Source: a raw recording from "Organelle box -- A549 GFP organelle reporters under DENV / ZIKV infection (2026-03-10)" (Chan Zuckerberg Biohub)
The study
Live A549 human lung adenocarcinoma cells, each well carrying one GFP-tagged organelle marker, were imaged in 3D every 6 h on a spinning-disk confocal in two uninfected wells, a Dengue-virus well and a Zika-virus well. The collection lets an organelle's appearance be compared with and without virus.

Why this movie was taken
It is one uninfected control field, well A2, among 31 control fields (wells A2 and B2) with this marker; 16 Dengue and 16 Zika fields are the comparison. It was not chosen for what it shows and may be uneventful. Left: GFP-tagged H2BC21, a chromatin marker, as the archive's maximum projection, which may not span the cells' whole depth; gamma 0.7, fixed contrast, brightest parts can saturate. Right: label-free phase of the same field, one plane, reconstructed from brightfield. 0.353 µm per pixel. Only 4 frames, at 0, 6, 12 and 18 h after the first frame, so cells can move, divide or detach unseen between frames. No virus was added to this well. No bleaching, drift or focus correction was added. Fields of one well may overlap and are not independent replicates.

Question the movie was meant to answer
Without virus, how do the chromatin signal, the nuclei and the cells in phase look at each time point, and what, if anything, changes over 18 h?

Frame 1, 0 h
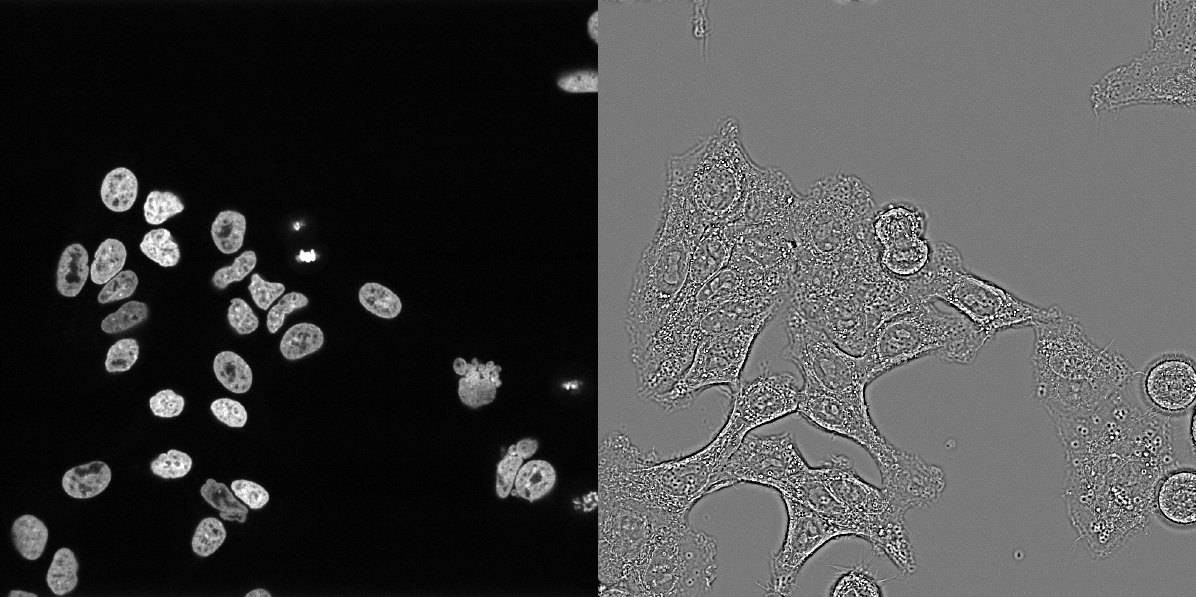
These are A549 cells, a lung adenocarcinoma line that grows as a spreading, migrating epithelial sheet. Their tagged H2B is a core histone built into nucleosomes, so its signal follows the DNA: diffuse in interphase, dense when chromosomes condense, and weak in nucleoli, where chromatin is sparse. Dengue and Zika replicate in the cytoplasm on ER membranes, yet some of their proteins enter the nucleus: Dengue capsid binds core histones, H2B included, in liver cells (PMC3164731), and Zika NS5 gathers in nuclear shells (PMC6953166). Virus could therefore touch chromatin directly; this virus-free well shows how much nuclei vary and turn over anyway.

At the start the population is attached and proliferating. Flat cells form a loose island with open edges, and most nuclei are smooth ovals with fine-textured chromatin and dark nucleolar gaps. One cell is finishing division: its two rounded halves are pinched together in phase, each holding a compact chromatin mass, the fainter one perhaps lying partly outside the projected depth. Near the right edge, one rounded cell carries a compact bar of chromatin, probably a metaphase plate seen edge-on, and another has clumped chromosomes, probably prometaphase.

Some nuclei are abnormal without virus. A flat cell right of the island has a nucleus budding into many small lobes, below it several unequal nuclei crowd together in vacuolated cytoplasm, and low in the island lies a wrinkled, folded nucleus with little tagged histone. Faulty earlier mitoses, common in aneuploid cancer lines, could explain these; early death is less likely while the cells remain spread.

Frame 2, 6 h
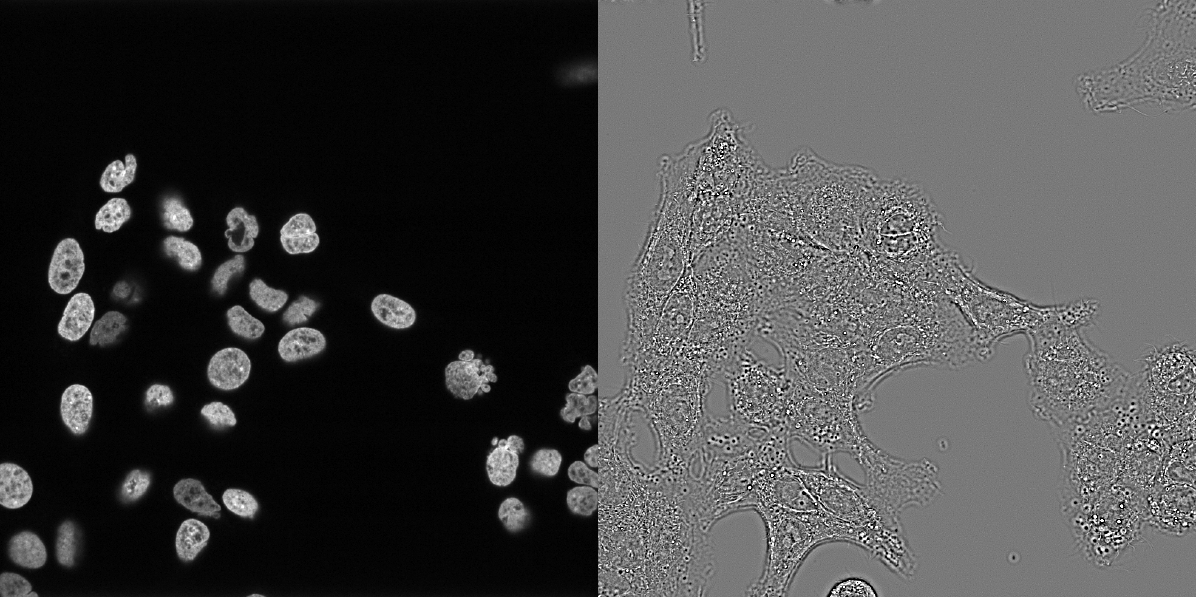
The three mitoses seen at the start have finished or been abandoned, and some of their nuclei look faulty. Where the late-dividing pair stood, two interphase nuclei are pressed flat against each other. Phase shows a bright line between them, but it runs only along their contact and no boundary continues into the spread cytoplasm on either side. This may be a binucleate cell whose cytokinesis regressed, although two tightly apposed daughters would look similar.

At the right edge, both rounded cells have flattened. Near the former metaphase plate lies a cluster of unequal nuclear lobes, probably from mis-segregated chromosomes or mitotic slippage; the former prometaphase region now holds separate, rounder nuclei. The six-hour gap leaves these lineages uncertain, but they support a mitotic origin for abnormal nuclei without virus.

The older multilobed nucleus persists in a spread cell, which weakens the early-death reading. Meanwhile the island has spread and closed some gaps, and cells now cover about 53% of the field, up from 49%; its nuclei have shifted and bent. Several nuclei are blurred, probably because they lie partly outside the imaged depth rather than losing histone. A few others, including the wrinkled one, were already dim at the start with crisp outlines, so those probably just carry less tagged H2B. No condensed chromosomes are visible now.

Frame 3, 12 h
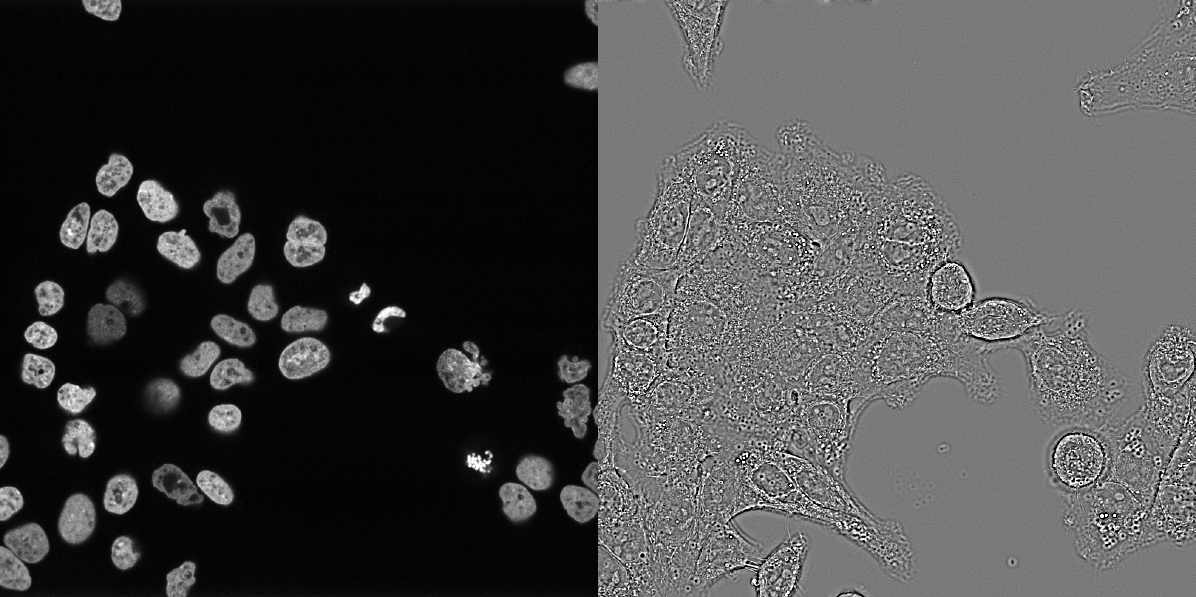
The control cells are dividing again. The spindle-shaped cell bridging the two cell groups has probably split: its single oval nucleus is replaced by two small, very dense chromatin masses, one crescent-shaped, in two adjoining cells, one round and the other still drawn out. Telophase fits best, since both cells look intact, though their chromatin is unequal and may be viewed at different angles. Lower right, a smooth, round cell carries condensed chromosomes, probably in prometaphase; they are short, round beads rather than threads, so a prolonged mitosis or fragmenting chromatin is possible. It sits where the nucleus with small buds lay, and its two neighbouring nuclei are still there, so that abnormal cell probably entered mitosis.

Along the island's left side, six or more nuclei, mostly 100 to 150 µm² and some close together, occupy territory that held three large ovals of about 190 to 220 µm². Unseen divisions would explain this, perhaps with cells migrating in.

The apposed nuclei have stayed pressed together for another six hours and grown larger nucleolar gaps, favouring a binucleate cell. The multilobed nucleus also persists in a spread cell, so gross nuclear defects are tolerated here without virus.

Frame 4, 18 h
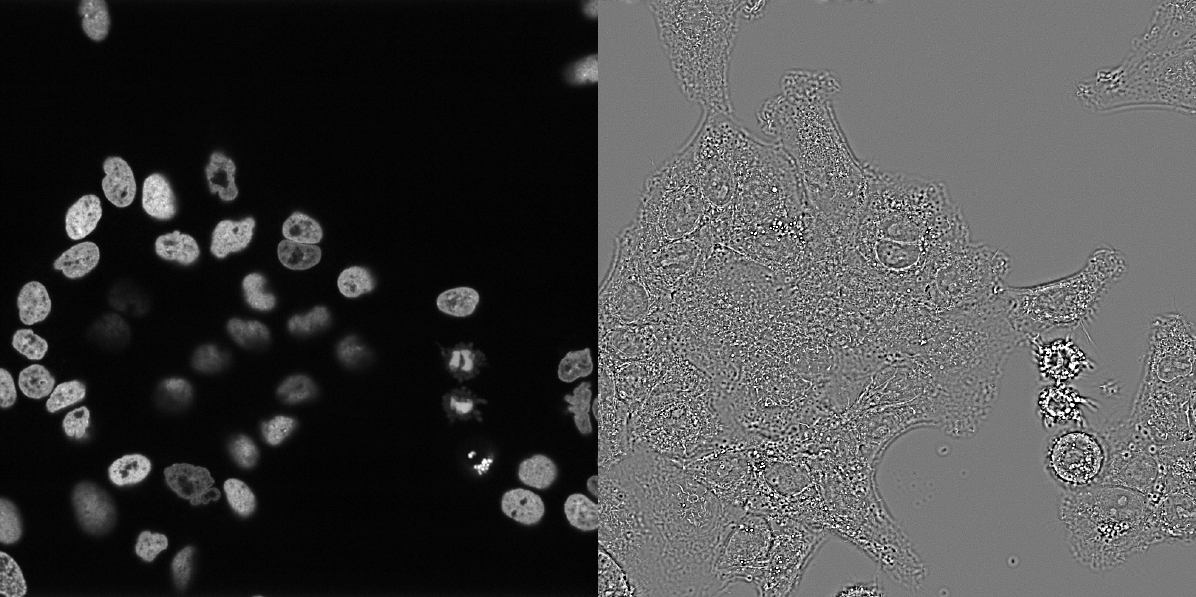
Divisions here are ending very differently. The spindle-shaped cell's division appears to have succeeded: its two dense chromatin masses are replaced by smooth oval nuclei in flattened cells, one in the island and one crawling beyond its edge, which supports telophase.

The smooth, round cell still carries condensed chromatin after six hours, now in fewer visible beads over less area, some perhaps outside the projected depth. Unless another cell has replaced it, this is too long for ordinary prometaphase, so mitotic arrest is likely. Drug-arrested A549 cells mostly slip out of mitosis and less often die in it (PMC9520339); which way this cell would go is not shown.

The spread cell with the multilobed nucleus is gone. Two small, blebbing cells occupy its place, each with dense chromatin inside a faint H2B haze. Two cells in place of one suggest it divided first. The haze fills the blebs, is stronger than around the arrested chromosomes, and the chromatin is less bright than theirs, so apoptosis is more likely than normal telophase; toleration of its defect may have ended.

The apposed nuclei remain paired, though a thin gap now separates them and one is dimmer, so two daughters are not excluded. The wrinkled nucleus low in the island has more distinct buds. Nuclei in the island's middle are blurrier while edge nuclei stay sharper, and phase loses the outlines of some of the dimmest, probably a depth effect rather than chromatin loss. An upper cell has reached the sheet and cells cover about 64% of the field, up from 56%, so spreading continues.

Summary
A549 cells grow as a spreading sheet. H2B tracks their DNA, fine-textured in interphase and compact in mitosis. At 0 h the loose island contained one late-dividing pair, and two rounded cells near the right edge were probably in metaphase and prometaphase. By 6 h all three had flattened. The pair's place held two pressed-together nuclei, and unequal lobes lay near the former plate, so some divisions were probably faulty.

By 12 h the island had closed most gaps, and clusters of smaller nuclei on its left side pointed to unseen divisions. The bridging spindle-shaped cell had probably just divided, and a round cell carried bead-like condensed chromosomes. By 18 h the bridging cell's probable daughters had flattened with smooth nuclei, whereas the round cell was still condensed, suggesting arrest. Two blebbing cells with dense chromatin had replaced the spread cell whose multilobed nucleus had persisted through 12 h.

The sheet therefore kept spreading and dividing while abnormal nuclei appeared, persisted or were probably lost. Six-hour gaps leave lineages inferred.

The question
Partly answered. Without virus, most nuclei remain ovals, textured with dark nucleolar gaps where they are in focus, and most cells stay flat and attached. Cell cover rises from about 49% to 64% of the field, and nuclei in view increase roughly one and a half times, through division plus some cells entering. The chromatin's form changes mainly through division: condensed figures at 0, 12 and 18 h, none visible at 6 h. Lobed, budded and paired nuclei, and probable death at 18 h, occur without infection, so these features alone cannot indicate Dengue or Zika.

Dimming of central nuclei, strongest at 18 h, comes with blur and probably reflects depth. Sharp nuclei also end somewhat dimmer, here and in two other control fields, so mild dimming over time is not a viral sign either; bleaching, slight defocus or less tagged histone could cause it. A few nuclei are dim but crisp throughout, probably from low tag level. One field cannot give control rates or show a viral effect; that needs the other control and infected fields.

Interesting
1. Abnormal nuclei may fail at their next mitosis. The multilobed nucleus persists from 0 to 12 h, then two blebbing cells occupy its place at 18 h. Nearby, a condensed cell appears at 12 h where a budded nucleus had been and remains condensed at 18 h. Death during or after mitosis is plausible; confidence is low to moderate. Five-minute imaging with tubulin and caspase-3/7 reporters would test it.

2. The apposed nuclei stay together from 6 to 18 h as the sheet moves around them, and the phase line between them does not extend past their contact. This suggests failed cytokinesis and a tetraploid binucleate cell. Confidence is low to moderate, because a thin gap and unequal brightness appear at 18 h. A membrane marker would show whether a boundary separates them, and centrosome counts would support or weaken tetraploidy.

3. Central nuclei blur by 18 h while edge nuclei stay sharper. The filling island may be thickening, lifting nuclei or stacking cells; confidence is low, because tilt or focus could contribute. Full-depth stacks with a membrane marker would distinguish these.

